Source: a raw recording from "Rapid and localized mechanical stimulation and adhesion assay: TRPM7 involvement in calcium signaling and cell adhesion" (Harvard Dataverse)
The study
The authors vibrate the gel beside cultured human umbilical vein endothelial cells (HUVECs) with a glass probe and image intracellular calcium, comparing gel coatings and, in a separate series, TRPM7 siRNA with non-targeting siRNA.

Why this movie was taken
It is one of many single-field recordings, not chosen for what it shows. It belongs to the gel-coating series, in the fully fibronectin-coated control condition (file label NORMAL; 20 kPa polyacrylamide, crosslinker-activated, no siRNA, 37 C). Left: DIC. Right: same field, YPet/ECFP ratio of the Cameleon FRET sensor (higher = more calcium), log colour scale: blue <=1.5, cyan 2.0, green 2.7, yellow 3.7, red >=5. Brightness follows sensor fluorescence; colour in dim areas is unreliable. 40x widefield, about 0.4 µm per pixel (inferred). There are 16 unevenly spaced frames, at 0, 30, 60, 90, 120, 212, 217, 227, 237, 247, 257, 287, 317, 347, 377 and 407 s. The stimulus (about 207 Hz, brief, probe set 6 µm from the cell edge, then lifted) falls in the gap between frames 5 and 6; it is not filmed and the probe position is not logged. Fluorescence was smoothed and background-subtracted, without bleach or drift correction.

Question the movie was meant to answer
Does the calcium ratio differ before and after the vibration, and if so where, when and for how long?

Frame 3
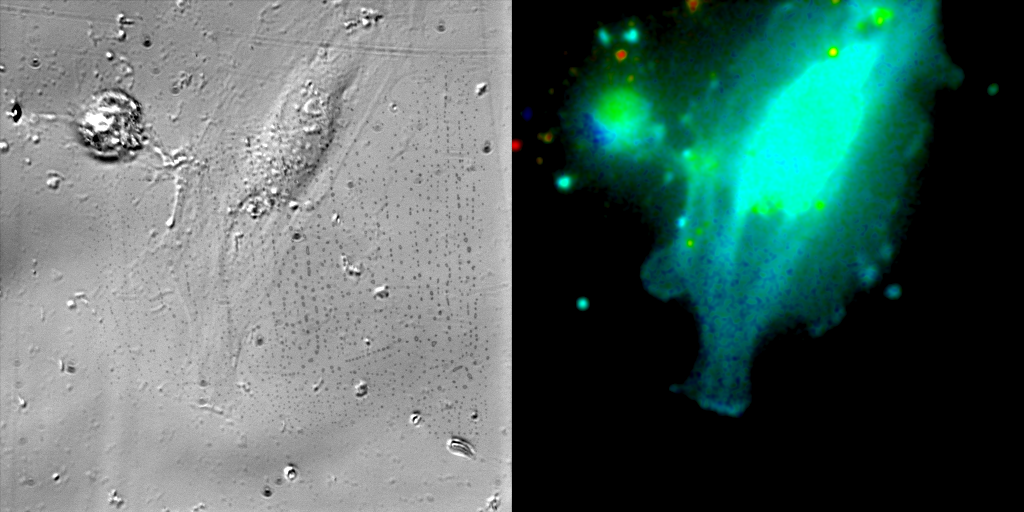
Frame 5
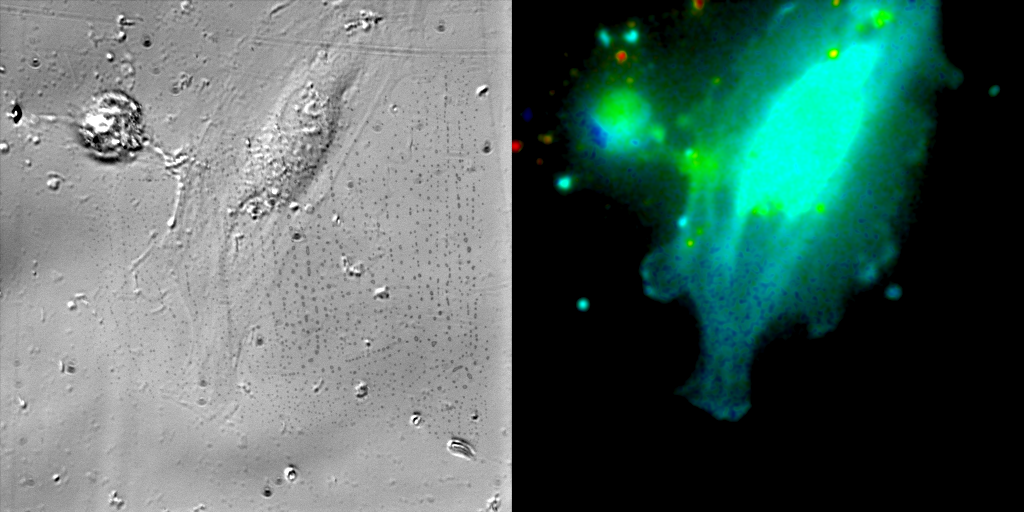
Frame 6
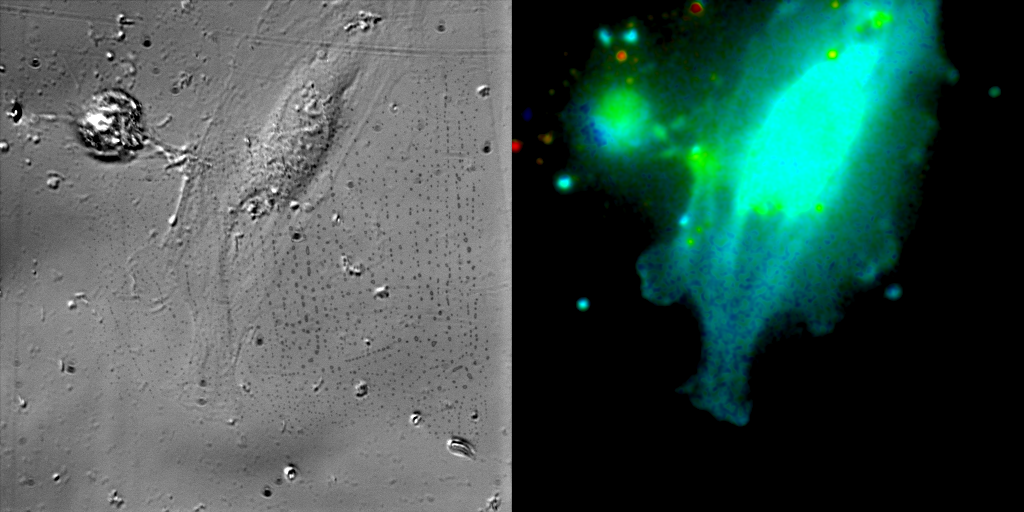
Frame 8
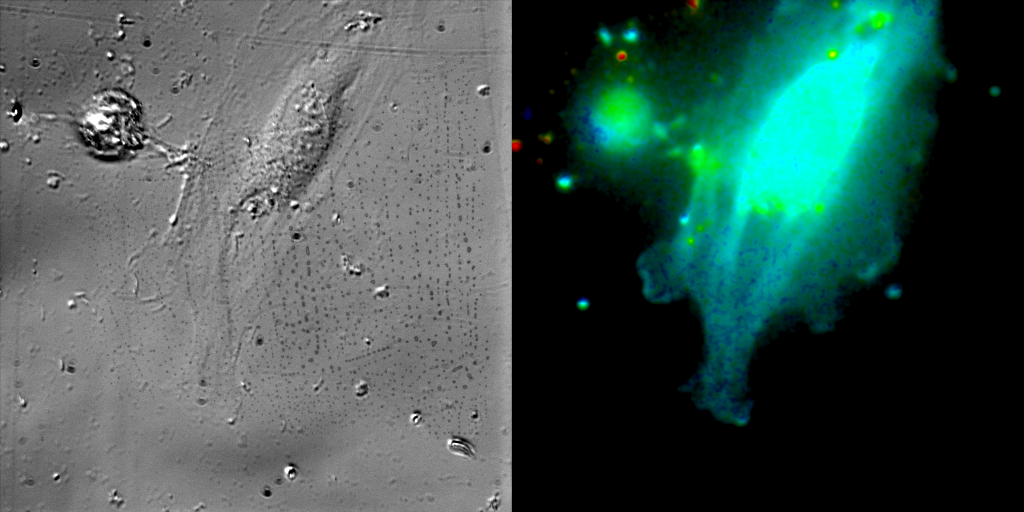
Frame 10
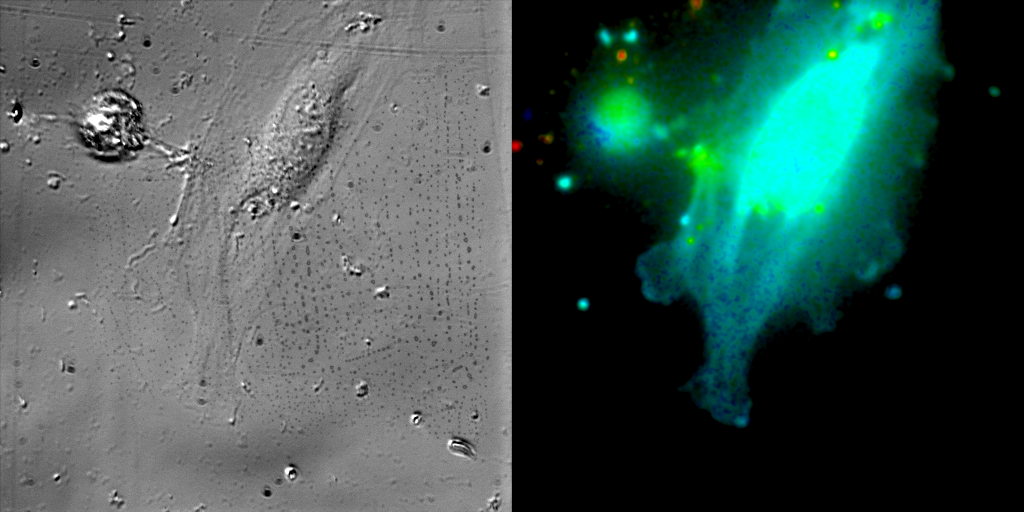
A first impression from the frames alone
One contact site shows repeated slow local ratio rises that never enter the body. Seen: the site rises at 90 s, eases, rises again near 257 s, and rises once more at 407 s, each time fading within about 20 µm. The rises take tens of seconds, slow for a brief channel-opening signal, and begin before stimulation. Inference: a cell-cell contact may act as a persistent calcium microdomain, through stretch-sensitive entry at an adhesion under tension or through signals from a dying neighbour such as local ATP leakage. Three rises at unequal sampling do not establish a rhythm.

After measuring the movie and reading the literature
Lasting calcium rise where two cells touch
At one place where a rounded cell's process touches a spread vessel-lining cell, the calcium-sensor ratio rose before any stimulus, stayed raised and brightened twice more within about 10-20 micrometres, but this is one contact, never tested by any perturbation, and local flashes also occur in two other cells, one of them at an edge with no neighbour in view.

The claim rests on one contact in one movie, and the tests that would give its cause cannot be made from these files: no insensitive sensor, no single-cell labelling, no perturbation, no raw channels.

A rounded cell is joined to the flank of a spread HUVEC by a branched process. There the ratio is 2.2-2.4 for the first minute, 2.83 at 90 s, then above 2.5 to the end, with a second rise at 257 s (2.81) and a third in the last frame (2.68). The first reader is right that local rises occur and begin before stimulation. Corrections: the first is in frame 4, the site does not return to its starting level, and the third has no recorded fall.

Discs elsewhere, with the top-right flash left out, vary less in 398 of 398; near that flash the smoothed variation almost equals the contact's. Focus and drift do not explain it, and a simulated channel shift gives at most 3% against 24%. The display was smoothed, background-subtracted and clipped in brightness, and widefield haze mixes neighbouring structures; this could widen the patch and carry part of the later rises, where brightness and ratio changes correlate moderately (0.45-0.47). At 90 s brightness is almost unchanged, so moving bright material is a poor account of the main step. A bead that I had read by eye as steady also rises in part when tracked, so I withdraw it as a control. The patch fades by about 20-25 µm, at an inferred pixel size; the body centre stays at 2.07-2.12, though the near flank rises slightly.

A role for contact is possible: a branch in the gap rises with the patch, and only here does the rise last. Against it, almost no new movement accompanies the 90 s rise and the rounded cell's centre stays flat.

Other movies show that unstimulated local rises are not unique to this site, but the count is small: 2 of 5, three events, none in the other three. Only one of these lies at an edge with no neighbour in view; the other movie's flashes are at a dim corner beside debris. All three fade within about 30 s, unlike the contact. I therefore do not claim a general property of these cells, nor that contact is irrelevant.

The source text read does not report it. The nearest opened work is PMC6685976, local flickers near traction hotspots in other cells. What remains new is one longer example at a HUVEC contact: real as a ratio change, untested as to cause, and of modest interest.

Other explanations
1. Contact-specific signal (tension, gap junction, paracrine ATP), about 25%. For: the centre is where the process inserts; a branch in the gap rises with it at 90 s (2.15 to 2.77, haze 2.45); only the contact stays raised. Against: under 1 px new local movement at 90 s, later movement of up to about 10 px without matching ratio (rough shifts); round cell's centre flat; no sign that it is dying was measured.
2. Signal in the neighbour's process foot: either account, undecidable with both cells fluorescent in widefield. For: Y-shaped hot structure at 257 s. Against: smooth gradient into the main cell's flank.
3. Optical mixing of overlapping structures with different baseline ratio, about 15%. For: spatial correlation of brightness and ratio change 0.45 for the second rise, 0.47 over time steps; the nearby bead follows in part. Against: brightness almost unchanged at the largest rise; rise-fall-rise at one place.
4. Response to the probe, under 5%: it begins before stimulation, and 2.64 before equals 2.64 after. A probe effect on the later rises alone is less firmly excluded.

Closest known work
Nearest opened: PMC6685976 (passages): spontaneous local Piezo1-dependent calcium flickers near traction hotspots. Same: local, no external force. Differs: neural stem cells and fibroblasts, TIRF, substrate adhesions, shorter-lived. Left as new: one HUVEC example at a cell contact lasting over 300 s.
PMC3203865 (passages): same group, local versus global HUVEC responses to vibration. Differs: stimulated, no contact.
PMC4422584 (source): does not report it in the text read.
Abstract only: PMC6791503, endothelial calcium signals at projections to smooth muscle; PMC6891240, spontaneous local endothelial signals. Not read: Tsai 2014, seen as a reference title.

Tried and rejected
Focus, drift, bleaching, noise; simulated channel shift (at most 3%); probe response for the first rise; frame-by-frame movement (rough); rhythm (three rises, uneven sampling). Tried and not decisive: bead as internal control (it rises too, withdrawn), overlap test (weak at 90 s, moderate at 257 s), assignment by branch discs. A further literature search was refused, quota used.

